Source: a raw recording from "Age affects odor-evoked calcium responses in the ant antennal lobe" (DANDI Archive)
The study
The authors image odour responses in the antennal lobe of living clonal raider ants (Ooceraea biroi) and ask whether odour coding differs between young, nurse-like ants (about two weeks old) and older, forager-like ants (about two months old). Ants receive five general odorants, two alarm pheromones or paraffin oil solvent.

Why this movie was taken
It is one of many recordings in that comparison, not chosen for what it shows. An 18-day-old worker (clonal line B; ie1-DsRed, ObirOrco-QF2, 15xQUAS-GCaMP6s) is given 48% ethylpyrazine, a general odorant, triggered from 2.4 to 7.4 s. Two-photon GCaMP6s reports calcium in Orco-positive olfactory sensory axons in the glomeruli. Right antennal lobe, up lateral, right anterior (the picture may be rotated or mirrored). Top row: mean of 4 planes 25-70 µm deep; bottom row: mean of 4 planes 85-130 µm deep; other glomeruli are missed. Left: fluorescence, with separate fixed contrast for each row. Right: dF/F against the first 3 volumes (dark grey no change, brighter a rise, black a fall of 25% or more). 40 volumes, 1.21 s apart, 0 to 47.18 s; 0.385 µm per pixel. Planes are aligned in x and y only, so depth shifts can cause flicker or mottling, and bleaching slow dimming; neither is corrected.

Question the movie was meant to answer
Does calcium in the antennal lobe glomeruli change around the ethylpyrazine stimulus, and if so where, when and in which direction?

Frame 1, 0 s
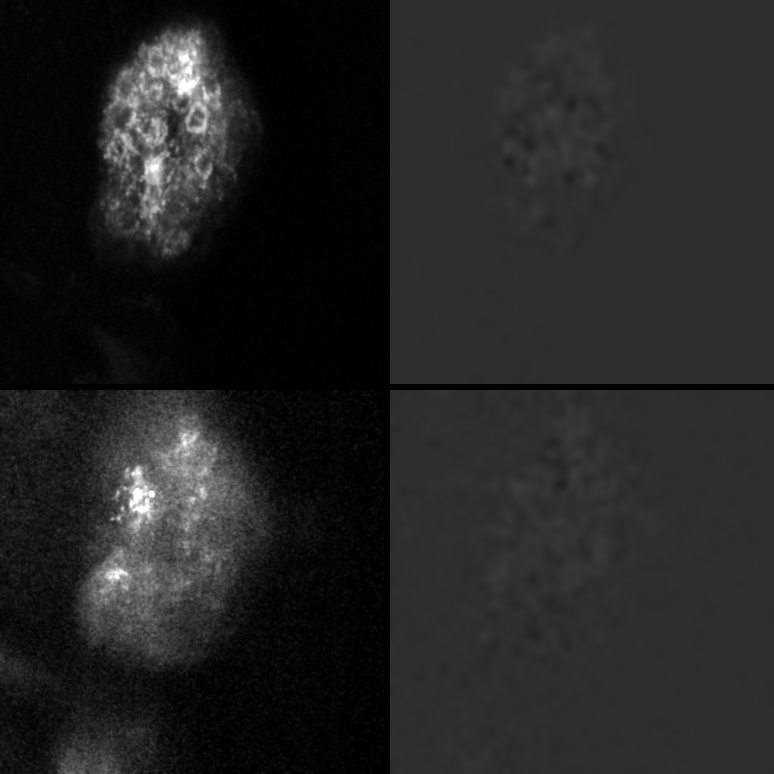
The antennal lobe, the ant's first olfactory relay, is here before odour arrives. Each olfactory sensory neuron in the antenna typically expresses one tuning receptor with the co-receptor Orco; neurons sharing a receptor generally converge on one glomerulus, and clonal raider ants have about 500 glomeruli. When odour opens the receptor-Orco channel, the neuron spikes, calcium enters its axon terminals and transmitter reaches projection neurons. GCaMP6s is in the Orco-positive sensory axons, so it reports this input; projection neurons and local interneurons are unlabelled, although inhibition from local cells could still lower terminal calcium.

In the shallow planes, sensory terminals form rings around darker centres, fitting the hymenopteran pattern in which these axons fill a glomerulus's outer rind. The deeper lobe is hazier, probably from light scatter, with a few clusters of bright, punctate terminals. Resting brightness mixes reporter level, axon density and resting calcium, so bright glomeruli need not be more active.

The terminals are at rest: dF/F is near zero at both depths, with only fine mottling, as expected for a volume that helps define the baseline. Ethylpyrazine, triggered at 2.4 s, will test which glomeruli receive its input, and whether their calcium rises or falls.

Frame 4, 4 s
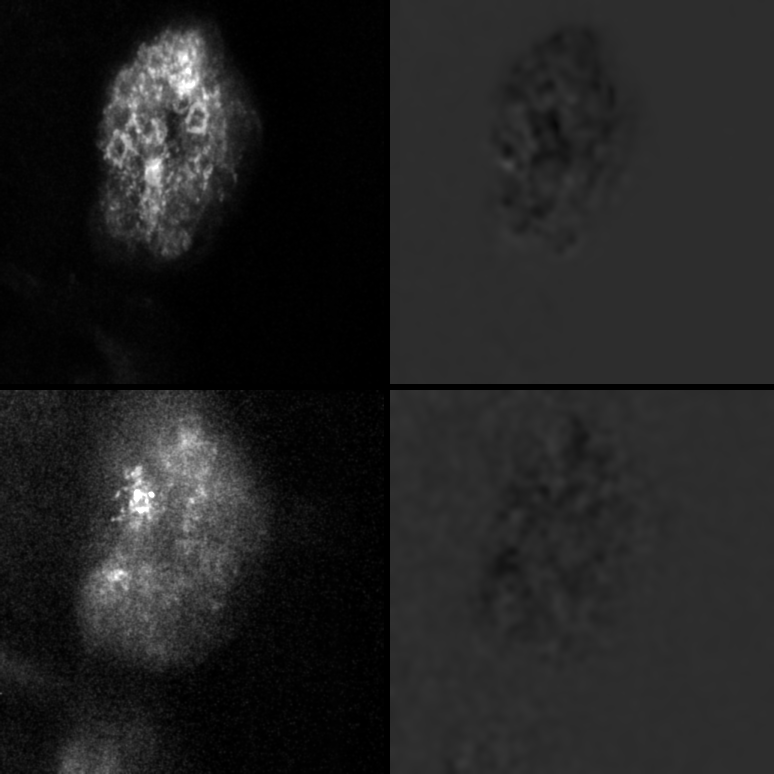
About 1.2 s after the trigger, no glomerulus shows a clear calcium rise. Instead GCaMP6s fluorescence has slipped by about 5% across the lobe at both depths. The slide was already under way between the first two volumes, before the trigger, so odour did not start it. Odour must still travel down the tubing and reach the antennal receptors, and GCaMP6s takes a few hundred milliseconds to brighten, so a strong input may simply not have appeared yet.

The fall is patchy, deepest in the middle and posterior part of the shallow lobe and, deeper down, around the lateral and posterior-medial clusters of terminals. Suppressed firing or presynaptic inhibition by local neurons could lower terminal calcium. However, a small depth shift probably contributes: one shallow posterior glomerulus now shows a sharper ring while its neighbours change outline, and the deep posterior-medial puncta look softer. Bleaching may add to it. A fall this broad, begun before the odour and without any activated glomerulus, is weak evidence for odour-driven inhibition.

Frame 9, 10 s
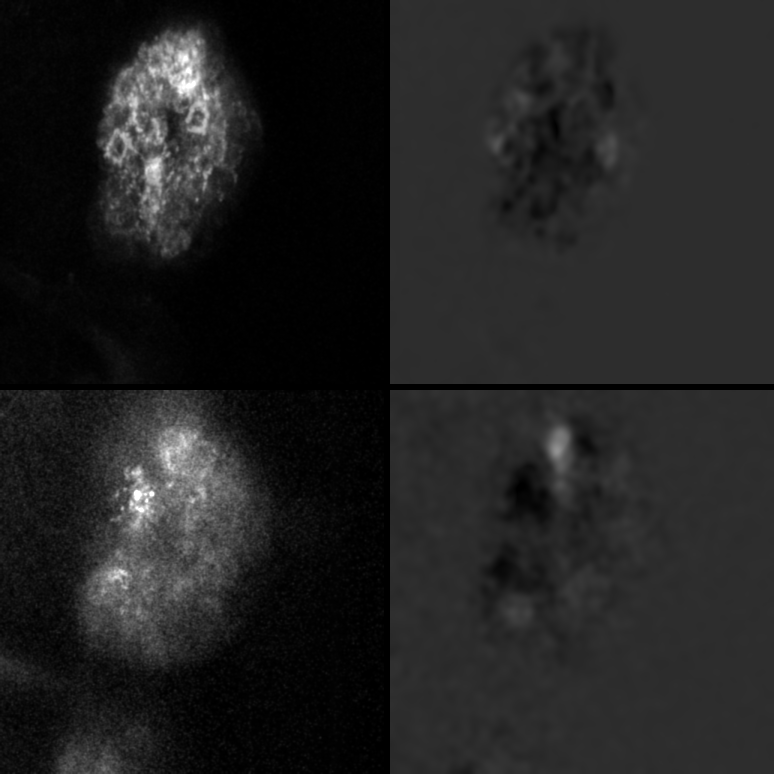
Ethylpyrazine now appears to drive one glomerulus in the lateral part of the deeper lobe. Its sensory terminals brighten from 6-7 s, clearly at 8 s, and reach about 60% above baseline at 10 s, while the rest of the deeper lobe stays slightly below baseline. As it brightens, the glomerulus stands out as a curved, punctate rim, the outer rind where its axons end.

The same glomerulus brightens with nearly the same onset and size when this ant receives ethylpyrazine in a repeat recording, but not when it receives propionic acid, although the tissue shifts there too. A chance depth shift therefore explains the rise poorly, and calcium entry through odour-driven firing explains it well. The signal is still climbing more than 2 s after the trigger ended. GCaMP6s is too fast to cause that delay, so odour probably reached the antenna late or lingers there.

A second, weaker rise, about 10%, begins beside the posterior-medial punctate cluster and also recurs in the repeat. Small shallow rises are less certain. Signal over the two punctate clusters falls, and the posterior-medial one changes from a compact spot to an arc, so some tissue movement remains and inhibition is not shown.

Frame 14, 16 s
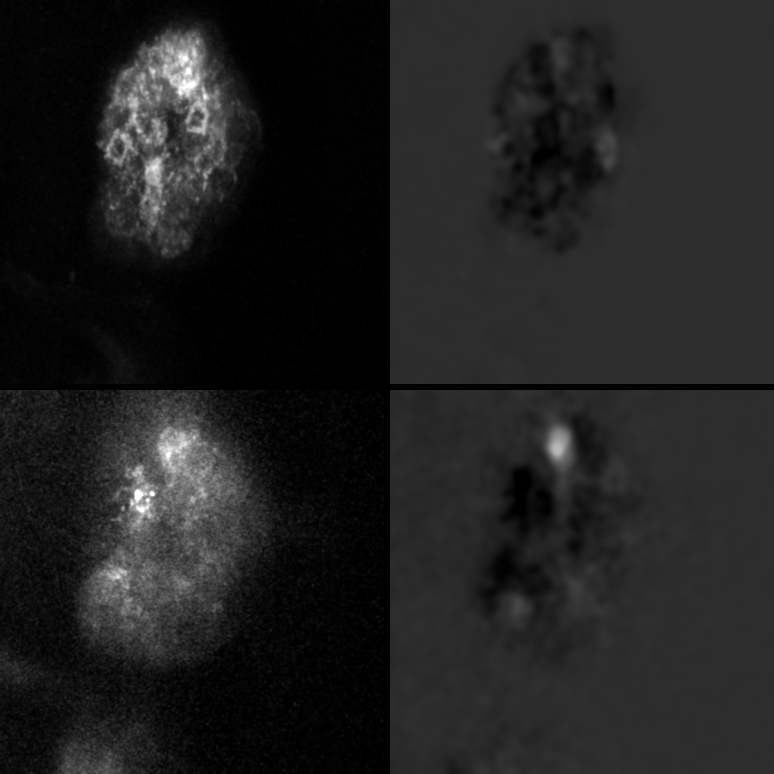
The lateral glomerulus in the deeper lobe sustains its response: GCaMP6s climbs to about 90% above baseline by 12-13 s and stays there to 16 s, almost 9 s after the trigger ended. GCaMP6s typically decays within a few seconds once calcium clears, so these sensory neurons probably keep firing, perhaps because ethylpyrazine lingers at the antenna or its receptor shuts off slowly. In fruit flies, some glomeruli likewise show calcium in sensory axons that starts with an odour and outlasts it (PMC5960692).

The plateau does not require a lasting depth shift, because the repeat ethylpyrazine recording reproduces it. The second glomerulus, beside the posterior-medial cluster, also peaks at about 20% around 13-16 s. The same place rises more in the repeat and falls with propionic acid, so it probably receives weaker input.

The two deep clusters of puncta stay well below baseline, the posterior-medial arc is shrinking, and shallow losses are slightly broader. Bleaching and small depth shifts can explain these losses, and comparable broad losses follow propionic acid, so they do not establish inhibition by ethylpyrazine. The weak shallow anterior-edge rise persists but is not clearly reproduced in the repeat.

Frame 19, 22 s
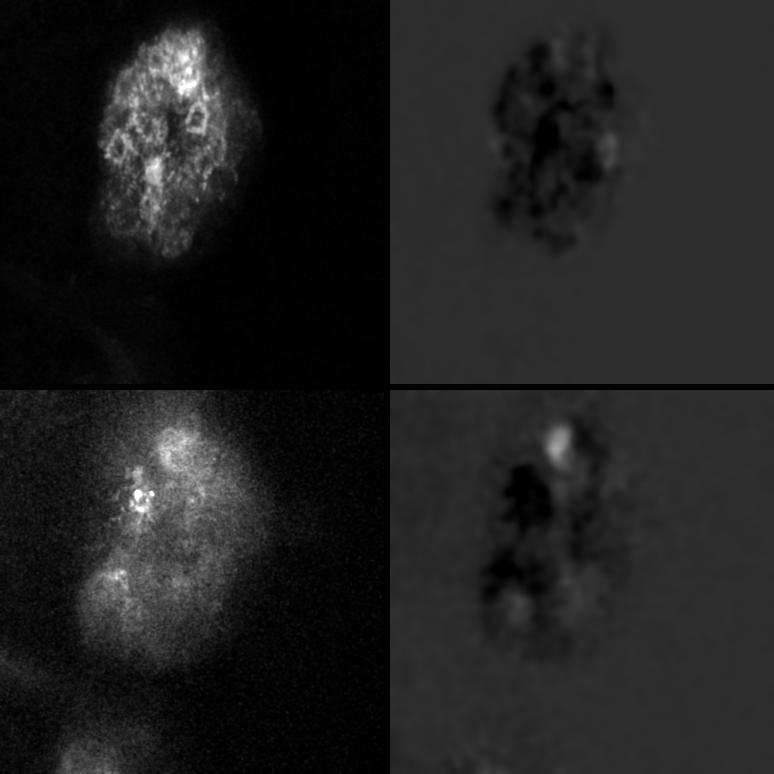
The lateral glomerulus in the deeper lobe begins to recover: its GCaMP6s signal slips from about 95% above baseline at 16 s to about 76% at 22 s, almost 15 s after the trigger ended. Falling terminal calcium would do this, as lingering ethylpyrazine clears or the sensory neurons adapt.

Bleaching and depth drift cannot account for most of the decline. The deeper lobe as a whole loses only a few per cent over the same interval, whereas this glomerulus loses about 20 percentage points, and its punctate rim keeps nearly the same pattern while it dims. That fits the same terminals holding less calcium. The second glomerulus, beside the posterior-medial cluster, eases in parallel.

Losses deepen slowly around both deep clusters of puncta and in the middle of the shallow lobe, and tissue just anterior to the lateral glomerulus stays dark. This background decline remains more like bleaching and drift than odour-driven inhibition.

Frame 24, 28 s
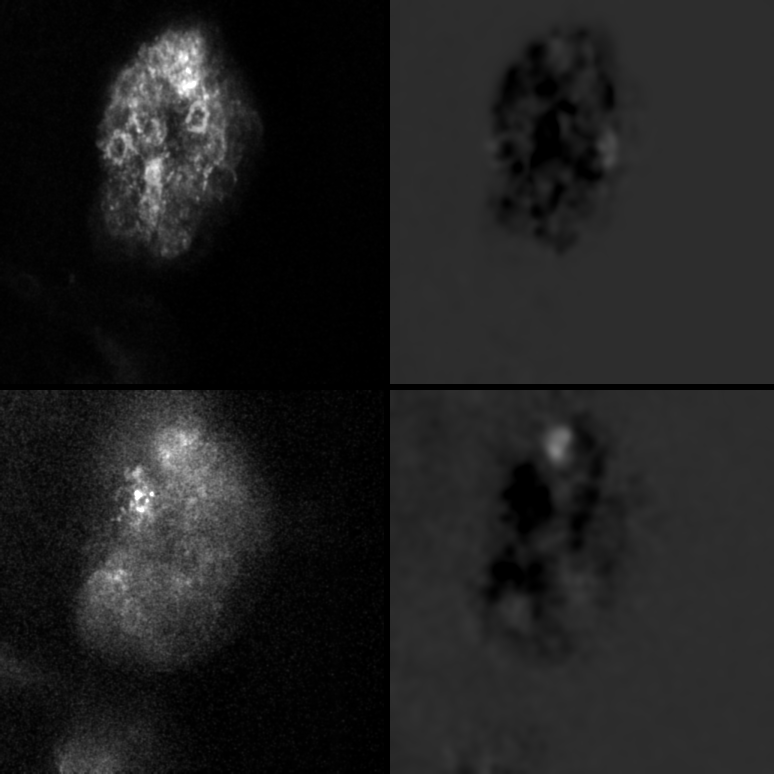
The lateral glomerulus in the deeper lobe continues its slow recovery: GCaMP6s is about 50% above baseline at 28 s, roughly half its peak, more than 20 s after the trigger ended. Its sensory neurons probably still receive fading input, which lingering ethylpyrazine could provide but this movie cannot show. Half-recovery is far slower than GCaMP6s alone would impose, so terminal calcium itself is probably slow to fall.

Losses meanwhile broaden through the shallow lobe, and deeper down a band of darkened tissue anterior to the lateral glomerulus now reaches farther medially. This band deepens and weakens between volumes, faster than bleaching would allow, so small depth movements probably add to a slow bleaching trend. The shallow terminals agree: a central glomerulus shows a more distinct ring, while the deep posterior-medial arc softens into scattered puncta. These changes in visible anatomy further weaken a reading of spreading inhibition, and no new glomerulus becomes active.

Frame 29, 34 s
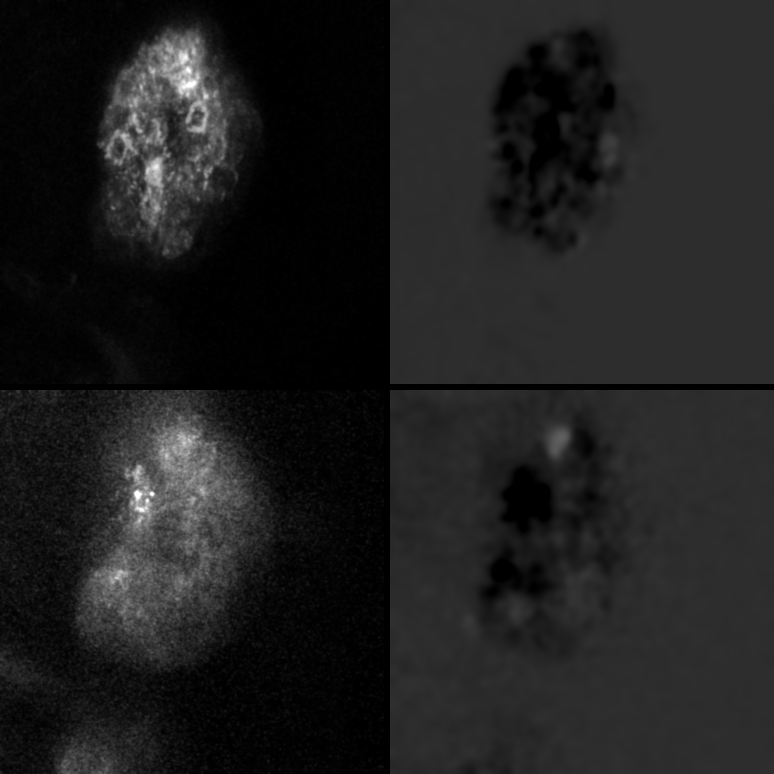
The lateral glomerulus in the deeper lobe keeps recovering smoothly, to about 30% above baseline at 34 s, while the rest of the antennal lobe rocks in depth on top of a slow decline. Its calcium probably remains raised more than 26 s after the trigger ended, and no new glomerulus responds.

Shallow losses deepen at 30 s, ease at 31 s, then deepen again by 34 s. The central glomerulus's ring of terminals breaks up at 30 and 34 s but is more complete at 31 s, so these apparent calcium losses track which part of the axon rind is being imaged. The cause may be muscle, gut or haemolymph movement, which this movie cannot identify. The weaker glomerulus beside the posterior-medial cluster is now near baseline and flickers with the same movement. The deep anterior band of loss weakens and partly returns, while loss around the lateral punctate cluster persists. Reversible losses that follow visible anatomy argue against lobe-wide inhibition.

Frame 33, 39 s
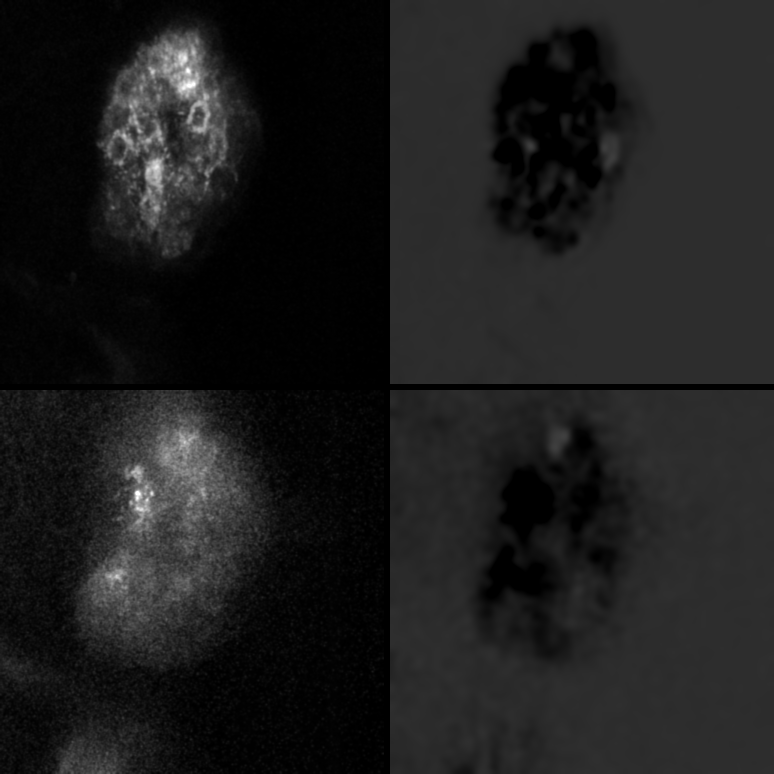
The antennal lobe most likely shifts in depth again, with no sign of fresh olfactory input. Shallow GCaMP6s losses ease at 35 s, build again through 38 s, then deepen sharply at 39 s, when losses also broaden in the deeper lobe. Bleaching cannot do this within one volume, and odour-driven inhibition is unlikely to begin about 32 s after the trigger ended. At the same volume the shallow central glomerulus's ring changes outline, and small rises appear beside strong losses, as expected if different parts of the axon rind enter and leave the planes.

The deeper lateral glomerulus fades from about 30% above baseline at 35 s to about 10% at 39 s. Part of the last step is the shared dip, but the decline before it continues the slow calcium recovery. Because the deeper lobe around it now sits about a quarter below baseline, this glomerulus is still bright relative to its surroundings. Deeper down, the anterior band of loss returns, and the small rise beside the posterior-medial cluster disappears. The weak shallow anterior-edge rise remains.

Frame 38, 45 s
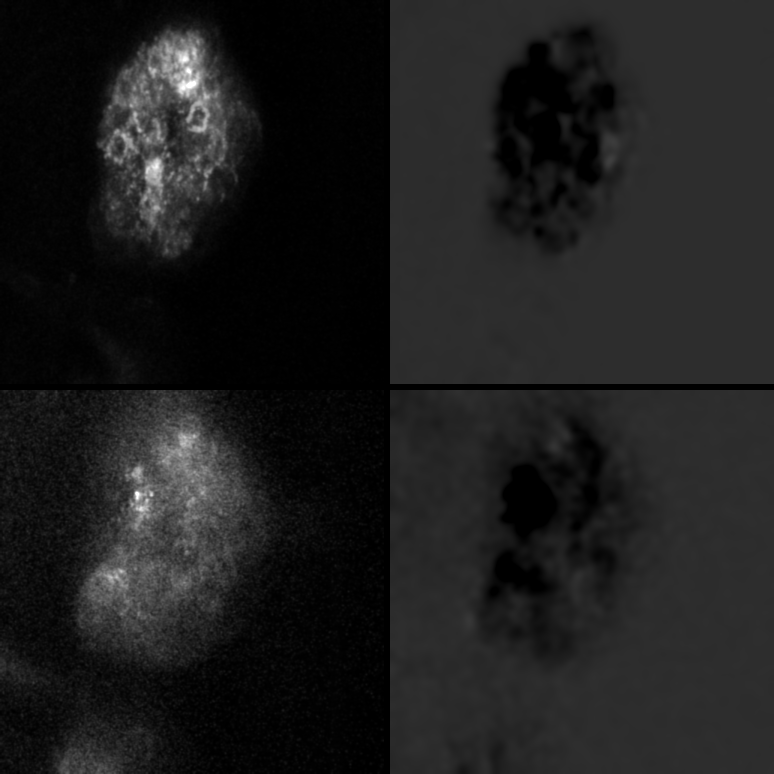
The antennal lobe partly recovers from the dip at 39 s, again without sign of new odour input. Within one volume, at 40 s, losses ease at both depths and the deeper lateral glomerulus brightens slightly, which points to tissue moving back toward its earlier depth rather than to sensory neurons firing together. The shallow central glomerulus's ring is again more complete at 40 and 45 s, while the small rise beside it at 39 s is gone.

The lateral glomerulus then fades to about its starting brightness by 45 s, nearly 38 s after the trigger ended. Its terminals have regained nearly the same pattern as before the odour, so the return probably reflects calcium clearing rather than the glomerulus leaving the planes. Recovery may be incomplete, because the surrounding deeper lobe has lost about a fifth of its signal and this glomerulus remains roughly a third brighter relative to it. Loss around the lateral punctate cluster remains strong; lasting displacement and bleaching are likely contributors.

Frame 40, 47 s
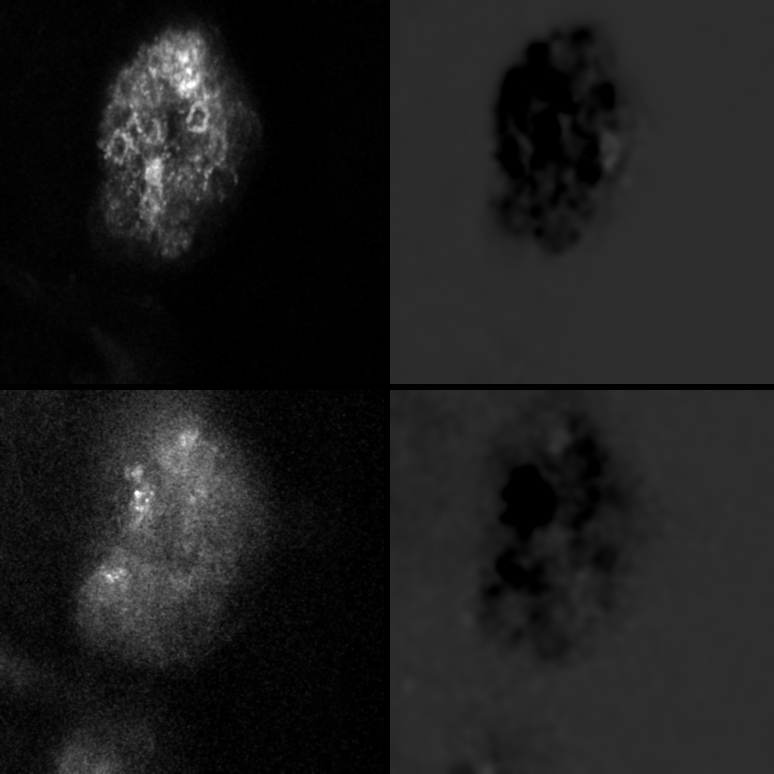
The antennal lobe ends the recording with small fluctuations and no new glomerulus activated, about 40 s after the trigger ended. The deeper lateral glomerulus is steady overall at its starting brightness at 46 and 47 s, although the surrounding lobe is still about a fifth dimmer than at the start, so some residual calcium may remain. Losses around both punctate clusters and the weak shallow anterior-edge rise persist, while the posterior-medial puncta look more compact at 47 s.

Overall, ethylpyrazine most likely excited the sensory neurons of the lateral glomerulus and, more weakly, those of one beside the posterior-medial cluster. The lateral response was slow, nearly doubled GCaMP6s signal and outlasted the trigger by tens of seconds. A repeat ethylpyrazine trial on this ant reproduces both sites and the lateral time course, whereas propionic acid activates neither. The broad losses probably reflect depth movement and bleaching rather than inhibition. Input to unsampled glomeruli remains possible, and paraffin oil trials would test for effects of airflow or solvent.

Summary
Odour opens receptor-Orco channels in antennal sensory neurons, and calcium enters their axon terminals in the glomeruli, where GCaMP6s reports it. Before the odour, these terminals showed uneven resting fluorescence, with shallow rings around darker cores and deep clusters of puncta. Ethylpyrazine, triggered from 2.4 to 7.4 s, slowly activated one lateral glomerulus in the deeper lobe. Its terminals brightened from 6-7 s, reached about 90% above baseline by 12-13 s, held that level to 16 s, fell to half by about 28 s and were near their starting brightness by 45-47 s. A second glomerulus, beside the deep posterior-medial puncta, rose by about 20% and faded sooner.

Fluorescence elsewhere mostly fell, starting before the odour, to about a fifth below baseline. Losses dipped sharply at 39 s and partly recovered at 40 s. Rings and puncta changed outline during these fluctuations, so the tissue was probably moving in depth while the reporter slowly dimmed.

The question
Yes: terminal calcium most likely rises in the deeper lateral glomerulus, beginning about 4-5 s after the trigger and lasting tens of seconds. In a repeat ethylpyrazine recording from the same ant, the same glomerulus rises with nearly the same onset, size and slow decay. With propionic acid it does not rise, although the tissue drifts there too. The weaker posterior-medial rise also recurs with ethylpyrazine alone. Small shallow rises are not clearly reproducible. Falls are broad, begin before the odour, keep growing after it and occur with propionic acid, so inhibition is not supported. No paraffin oil trial was compared, and input to missed glomeruli remains possible.

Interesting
1. The lateral glomerulus's response is still half its peak about 20 s after the trigger ended, much slower than GCaMP6s decay. Lingering ethylpyrazine, a slowly closing receptor or slow calcium clearance could each sustain it. The slow course is clear and repeats; its cause is unknown. An odour sensor at the antenna with recordings of sensory-neuron spikes would separate these.

2. Sensory axons form sharp rings in some shallow glomeruli but fill others more evenly, including a bright elongated patch near the lobe's middle. Glomeruli may differ in axon arrangement, or the planes may cut rinds and cores differently. The variation is clear, its cause uncertain. High-resolution stacks with synaptic and projection-neuron labels would separate these.

3. Signal around the lateral deep puncta ends about 40% below baseline in both ethylpyrazine recordings, roughly twice the loss of the deeper lobe or more. Both recordings start equally bright there, so the loss seems reversible and not simply permanent bleaching. Resting calcium might fall, but the loss follows a different course in each recording, so depth displacement may be the cause. Confidence in a calcium change is low. A calcium-independent marker in the same axons, with three-dimensional alignment, would distinguish these.

